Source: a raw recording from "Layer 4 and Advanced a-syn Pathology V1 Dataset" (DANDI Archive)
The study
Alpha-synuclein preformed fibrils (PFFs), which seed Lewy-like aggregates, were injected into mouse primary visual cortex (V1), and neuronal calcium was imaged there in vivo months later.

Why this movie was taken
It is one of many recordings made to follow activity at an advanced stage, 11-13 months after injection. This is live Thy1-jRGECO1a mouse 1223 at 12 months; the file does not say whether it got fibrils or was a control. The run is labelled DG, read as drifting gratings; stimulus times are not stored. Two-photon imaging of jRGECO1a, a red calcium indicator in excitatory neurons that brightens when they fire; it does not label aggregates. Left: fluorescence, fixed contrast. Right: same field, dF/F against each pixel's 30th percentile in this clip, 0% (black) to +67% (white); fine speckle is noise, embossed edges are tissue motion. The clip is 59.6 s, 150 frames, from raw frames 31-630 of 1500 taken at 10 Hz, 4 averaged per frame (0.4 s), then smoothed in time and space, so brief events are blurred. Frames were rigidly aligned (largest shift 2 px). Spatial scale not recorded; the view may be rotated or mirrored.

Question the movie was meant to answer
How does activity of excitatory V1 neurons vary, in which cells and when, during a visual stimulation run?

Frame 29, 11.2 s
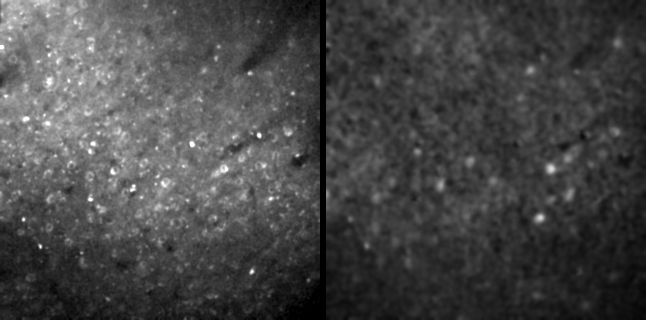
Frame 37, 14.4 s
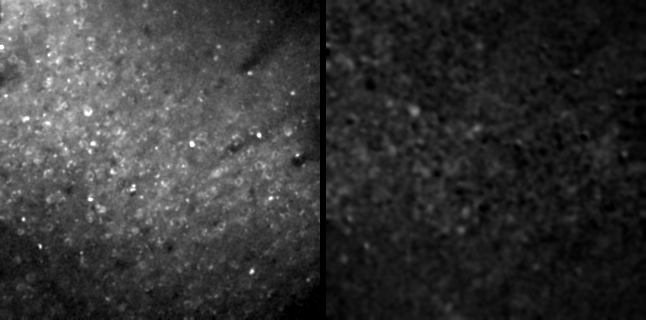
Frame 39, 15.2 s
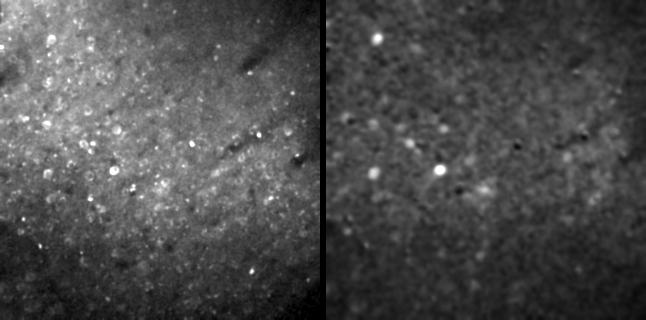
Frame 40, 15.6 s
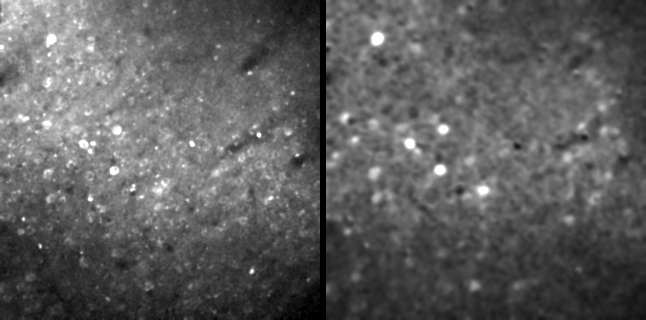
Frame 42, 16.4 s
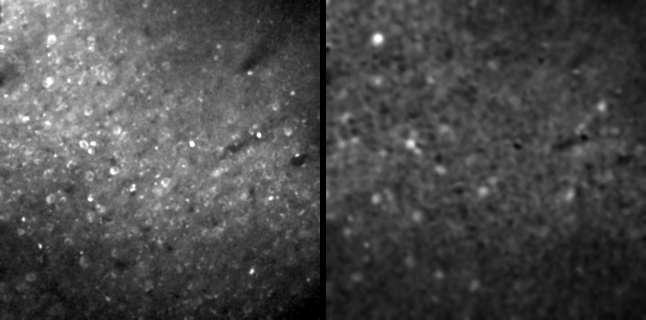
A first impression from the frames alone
Neurons seem to split into two phase classes of the 4 s cycle. The notes rest late-cycle firing on one neuron. Seen: a second, lower-central cell reappears at the same position at 10.0, 13.6, 22.0 and 34.0 s, all about 1.6-2.0 s into a 4 s cycle counted from 0 s. That matches the upper-left-of-centre neuron at 14.0, 26.0, 38.0, 45.6 and 57.6 s. The central soma instead peaks mostly near the other phase (about 12.0, 28.4-28.8, 32.0 and 47.6 s), when the neuropil is rising or high, with exceptions at 16.8 s and weakly at 57.6 s. Inference: ON versus OFF or late responses to a grating, or inhibition of one set while the other fires. Peak times are only good to about 0.4-0.8 s because of smoothing, and cells were matched by eye.

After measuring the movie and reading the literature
Two neuron groups fire at opposite cycle times
In one recording of mouse visual cortex during a stimulus run, 41 of 108 measured active spots followed a 4-second rhythm in a consistent way, 14 of them at one time in the cycle and 27 about two seconds apart from those, as expected if different cells respond to different parts of a repeating display.

What cannot be tested comes first. The file holds no stimulus times or directions, so whether cells answer a grating appearing, disappearing or moving is unknown. Two groups also do not replicate convincingly: 0 of 4 other grating runs has a second group clearly above the false-positive floor.

What is seen is solid in this one recording. Activity rises and falls every 4.00 s. Of 108 active spots, 41 lock to that rhythm at the same phase whether or not surrounding haze is divided out: 14 at one time and 27 about 2 s apart. Choosing spots from the average image instead gives 14 and 35 of 250. When spots were chosen from the first half, 23 of 24 fired at the same time in the second. The strictest test, counting only large raw transients, keeps fewer, 8 and 4 of 49 cells.

The reader's three cells behave broadly as described. The lower-central cell peaks at 1.6-2.4 s of the cycle in 12 of 13 events and the upper-left at 1.6-2.0 s in 8 of 9, while the central cell prefers the other part in 10 of 14. All have off-phase events, and the upper-left cell misses the strict list.

Could processing have made this? Smoothing (0.4 s frames, 1-2-1 averaging) blurs peaks by under a second but cannot create a stable 2 s separation. Neuropil handling can bias: raw signals lean to the haze's phase, and division makes weak opposite-phase signals at random spots, 13 of 100. Each group survives the method biased against it, but some of the 41 may be contaminated. Motion is sub-pixel, and the modulation is proportional to brightness with essentially zero offset, unlike leaked light. The clip covers 60 of 150 s, only 15 cycles. Display saturation clips the tops of two cells' transients.

The 4 s rhythm itself is present in all five grating runs and not in the spontaneous run, a weak control with few events.

The best explanation, inferred, is a display with two epochs about 2 s apart and cells preferring one or the other. Sensor lag is unlikely (half-decay under 0.2 s). A slowly drifting grating should spread phases. Inhibition of one group by the other gets no support from cycle amplitudes (correlation -0.02), nor are groups spatially separate.

The nearest paper opened, PMC9072422, already reports separate ON and OFF cells in mouse V1. No source paper was found. This is an ordinary stimulus response, with no testable link to alpha-synuclein.

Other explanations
(1) Neuropil processing: subtraction and raw signals favour the neuropil-phase group (raw 44 of 54), division favours its opposite; random off-cell ROIs lock in 13 of 100 after division, in both phases. Each group survives the method biased against it (10 of 54 near 1 s in raw; 17 of 40 near 3-4 s in ratio), and the joint test keeps both, so this alone is about 7%; some of the 41 may still be contaminated. (2) Slow 0.25 Hz drifting grating with simple-cell phases: would spread phases; about 8%, untested. (3) Suppressed-by-contrast cells or release of inhibition in the grey epoch: a subtype of the best reading, untested. (4) Rebound or late response to the same grating: not excluded; sensor lag is unlikely, half-decay 0.11-0.18 s in this kind of mouse. (5) One group inhibiting the other: no support, between-group cycle-amplitude correlation -0.02, but within-cycle inhibition untested. (6) Motion, bleaching or screen-light leak: under 2%. (7) Fibril pathology: untestable, treatment unknown.

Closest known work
Nearest: PMC9072422 (opened, passages): mouse V1, GCaMP6s; 55% OFF, 27% ON, 18% both. Same: separate V1 cells prefer opposite luminance transitions. Differs: receptive-field mapping rather than a grating cycle, and it reports ON/OFF clustering, whereas our groups are not clustered (same-group neighbours 0.42 vs 0.50 by chance). Left as new: only that such a two-group split is seen in this one unpublished recording. PMC4537103 (opened, passages): late V1 responses after 50 ms grating flashes, and mention of the well-known OFF response; differs: flashes, and the late LFP response is absent above 200 ms. PMC6181368 (opened, passages): Thy1-jRGECO1a V1 responses to 1 Hz drifting gratings; same sensor, no epoch groups in passages read. PMC8643497 (opened, passages): alpha-synuclein seeding with cortical calcium imaging; no grating-epoch analysis in passages found. PMC11785254 and PMC7092962: opened, searched words not found. PMC11039481: abstract only.

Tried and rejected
Ratio-only bimodality as replication: R2 was significant in 4 of 4 other grating runs, but division creates antiphase signals and the joint test does not keep it. Fixed direction sequence: cycle autocorrelations at lags 1-9 within +/-0.14. Spatial segregation: p 0.93. Opposition between groups: correlation -0.02. Following the same cells across movies: registration correlations -0.001, 0.04, -0.12. Common run clock: group times roughly align but whole-field phases do not, so suggestive only. An earlier draft counted 11 of 13 lower-central peaks; 12 of 13 at 1.6-2.4 s is correct.

